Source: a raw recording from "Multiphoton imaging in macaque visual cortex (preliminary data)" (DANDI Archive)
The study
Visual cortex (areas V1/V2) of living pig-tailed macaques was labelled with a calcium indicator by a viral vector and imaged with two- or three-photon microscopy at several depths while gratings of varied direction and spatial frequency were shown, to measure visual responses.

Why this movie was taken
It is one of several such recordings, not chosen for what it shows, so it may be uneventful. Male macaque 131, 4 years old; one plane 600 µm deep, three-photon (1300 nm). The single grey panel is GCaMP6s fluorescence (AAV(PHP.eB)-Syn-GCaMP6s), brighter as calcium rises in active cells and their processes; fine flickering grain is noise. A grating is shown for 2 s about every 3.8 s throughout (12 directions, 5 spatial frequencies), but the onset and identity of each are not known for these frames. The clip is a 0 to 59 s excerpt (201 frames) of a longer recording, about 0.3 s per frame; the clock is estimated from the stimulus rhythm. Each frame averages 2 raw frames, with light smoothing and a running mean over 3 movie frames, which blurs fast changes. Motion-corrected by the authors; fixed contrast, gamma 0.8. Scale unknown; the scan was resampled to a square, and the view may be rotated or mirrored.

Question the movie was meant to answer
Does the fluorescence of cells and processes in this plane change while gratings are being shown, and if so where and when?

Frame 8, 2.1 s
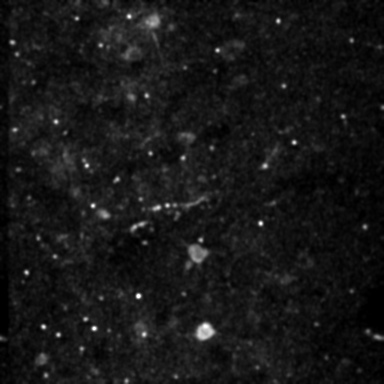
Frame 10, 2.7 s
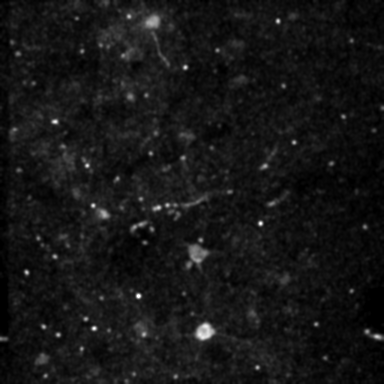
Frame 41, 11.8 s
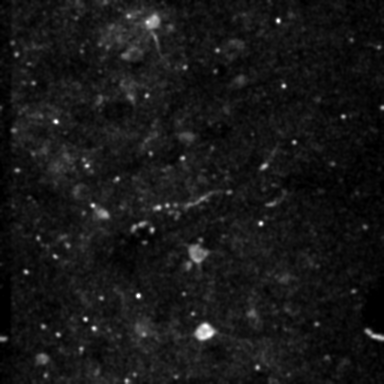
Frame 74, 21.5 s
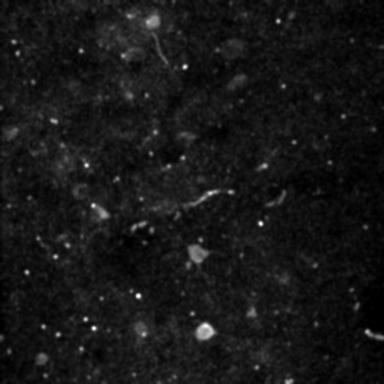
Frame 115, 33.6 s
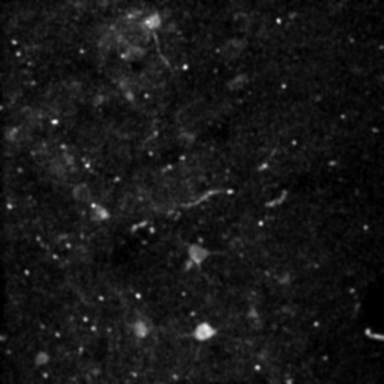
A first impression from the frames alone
A beaded neurite smears into a diffuse glow, then loses its beads and does not regain them by the end. Seen: bright, separate beads persist through about four breathing cycles (0 to 13.3 s). At 15.0 s the same stretch is a brighter, blurred glow, at 16.8 s it is a smooth line, and by 21.5 s it has faded to a faint trace that stays faint to 59 s. The arc of beads and the small hook-shaped piece just beside it keep their usual appearance at both phases of the movement, so a general depth shift does not explain it. Established: varicosities can change volume, and GCaMP brightness follows both calcium and indicator amount. Inference: a local calcium surge followed by clearance to below the starting level, reversal of bead-like swelling, local rupture with leak of indicator (the glow looks wider than the neurite), or a small local displacement. A change from beaded to smooth within a few seconds is not predicted by the grating protocol.

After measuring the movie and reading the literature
Beads on a nerve fibre dissolve in turn
In one recording from a living monkey's visual cortex, three neighbouring bright beads on one thin nerve-cell branch faded away in turn within about 7 seconds, two of them through a spreading glow, and had not returned 38 seconds later.

The deciding tests cannot be run: there is no second colour, z-stack, dye-entry test, laser power or footage beyond 59 s. What follows is one event on one process.

Three large beads sit in a row at the left of a thin process above an angular neuron. For 13 s they pulse with breathing and otherwise stay. Then all 3 of 3 are lost. The second dissolves into a cloud at 13.9-14.5 s; the first broadens at about 16 s and is mostly gone by 18 s; the third fades with no clear cloud of its own. None returns by 59 s.

The loss survives matching for breathing phase, while a hook-shaped piece a few pixels away and a lone dot are unchanged; only the extreme end of the earlier phase range goes unchecked. Of 111 bright spots, the 4 that fall below 0.6 are all on this stretch. The glow is wider than the fibre and its halo exceeds all 92 comparison boxes. With local background removed, summed signal climbs about 2.7-fold by 15.9 s and is mostly gone by about 21 s.

Processing is unlikely to have made this. Pair averaging, light smoothing and the three-frame mean blur roughly a second, so exact onsets are soft, but the glow lasts several seconds. The authors' motion correction could hide a small local shift, but would not be expected to empty one stretch. The excerpt does hide what came before and any later recovery.

The far part of the process brightens 2.5-4-fold. This counts partly against a simple story. It was already climbing over the first 13 s, more than any other of 111 spots, and the middle between beads and far part, including a dim gap, does not rise. A calcium wave spreading from a breach is therefore not supported, and continuity is assumed from alignment.

I commit, at about 55%, to loss of membrane integrity at beads of an already abnormal neurite, with indicator leaking, brightening in calcium-rich fluid and dispersing. The bead loss and halo are seen; leak, calcium, injury and cause are untested. A calcium surge in intact or overlapping processes (17%), de-beading, destroyed granules or local displacement remain possible.

Nothing comparable was found in 5 other movies, but only 46 of their 130 spots could have revealed it.

The nearest paper opened, PMC7508847, shows calcium-rich spheroids rupturing in cut, cultured axons over tens of minutes; PMC11581001 shows GCaMP6s beads vanishing in injured zebrafish nerve. What remains new is a single seconds-scale, bead-by-bead example in primate cortex, which may still be a laser effect.

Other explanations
(a) Calcium surge then clearance in the intact neurite, or in an overlapping or blurred out-of-focus process, about 17%. For: signal rises before it falls; the far part brightens independently; one colour only. Against: ordered, lasting loss of punctate structure to far below its start.
(b) De-beading or redistribution of volume, about 10%. For: swelling is reversible in print; far part gains. Against: halo wider than the fibre, nearly empty stretch afterwards, unchanged middle.
(c) Destruction or bleaching of absorbing or autofluorescent granules, about 10%. For: bead identity unproved. Against: summed signal rises first.
(d) Local displacement or depth change, about 6%. For: extreme positive phases are not re-sampled and there is no z-stack. Against: phase matching and unchanged neighbours.
(e) Display, saturation or processing artefact, under 2%. At most 2 saturated pixels in sampled frames; no isolated break in frame correlation.

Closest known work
Passages only were read in each opened paper.
NEAREST: PMC7508847 (opened). Calcium-rich axonal spheroids rupture and release material in cultured mouse sympathetic axons after injury. Same: beads, rupture, release. Differs: culture, deliberate cut, dextran entry from about 50 min.
PMC11581001 (opened). In vivo zebrafish GCaMP6s spheroids shrink, break down or disappear uniformly after laser axotomy, confirmed with a DsRed fill. Same: bead loss in vivo. Differs: peripheral nerve, hours, known injury.
PMC12502544 (opened). Beads with persistently high GCaMP6s signal that block dendritic calcium spread, mouse pups. Same: bright beads as an injury sign. Differs: no rupture in passages read.
PMC8612704 (opened). Calcium influx precedes membrane failure in injured cultured axons. Same: calcium first. Differs: culture, hours.
PMC4703956 (opened). Laser dendrotomy gives beading, swelling or transection; lost fluorescence need not be lost material. Bears on the photodamage and bleaching rivals.
PMC6329792 (opened). Three-photon damage limits in mouse; bears on photodamage only.
PMC10947354 seen as abstract; PMC6880466 not available.
LEFT AS NEW: a single seconds-scale, bead-by-bead loss with a halo in primate cortex; not found in the searches made.

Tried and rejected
Depth phase: does not explain the loss over the re-sampled range. Beads sliding along the fibre: no oblique track. Field-wide bleaching: global mean stable. Chance halo: exceeds all 92 null boxes.
My own first claim that the two ends form 'one connected neurite' is dropped: the middle does not change. The uncorrected sum of a check is replaced by the locally corrected one.
Two somata also brighten lastingly. At (142,327) the clearest step is at about 24-26 s; at (130,14) at about 38 s; both also drifted up slowly earlier. This may be ordinary activity, drift or tissue stress; no link to the beads is shown.
No diffusion coefficient: scale unknown. First other-movie script failed, rewritten.

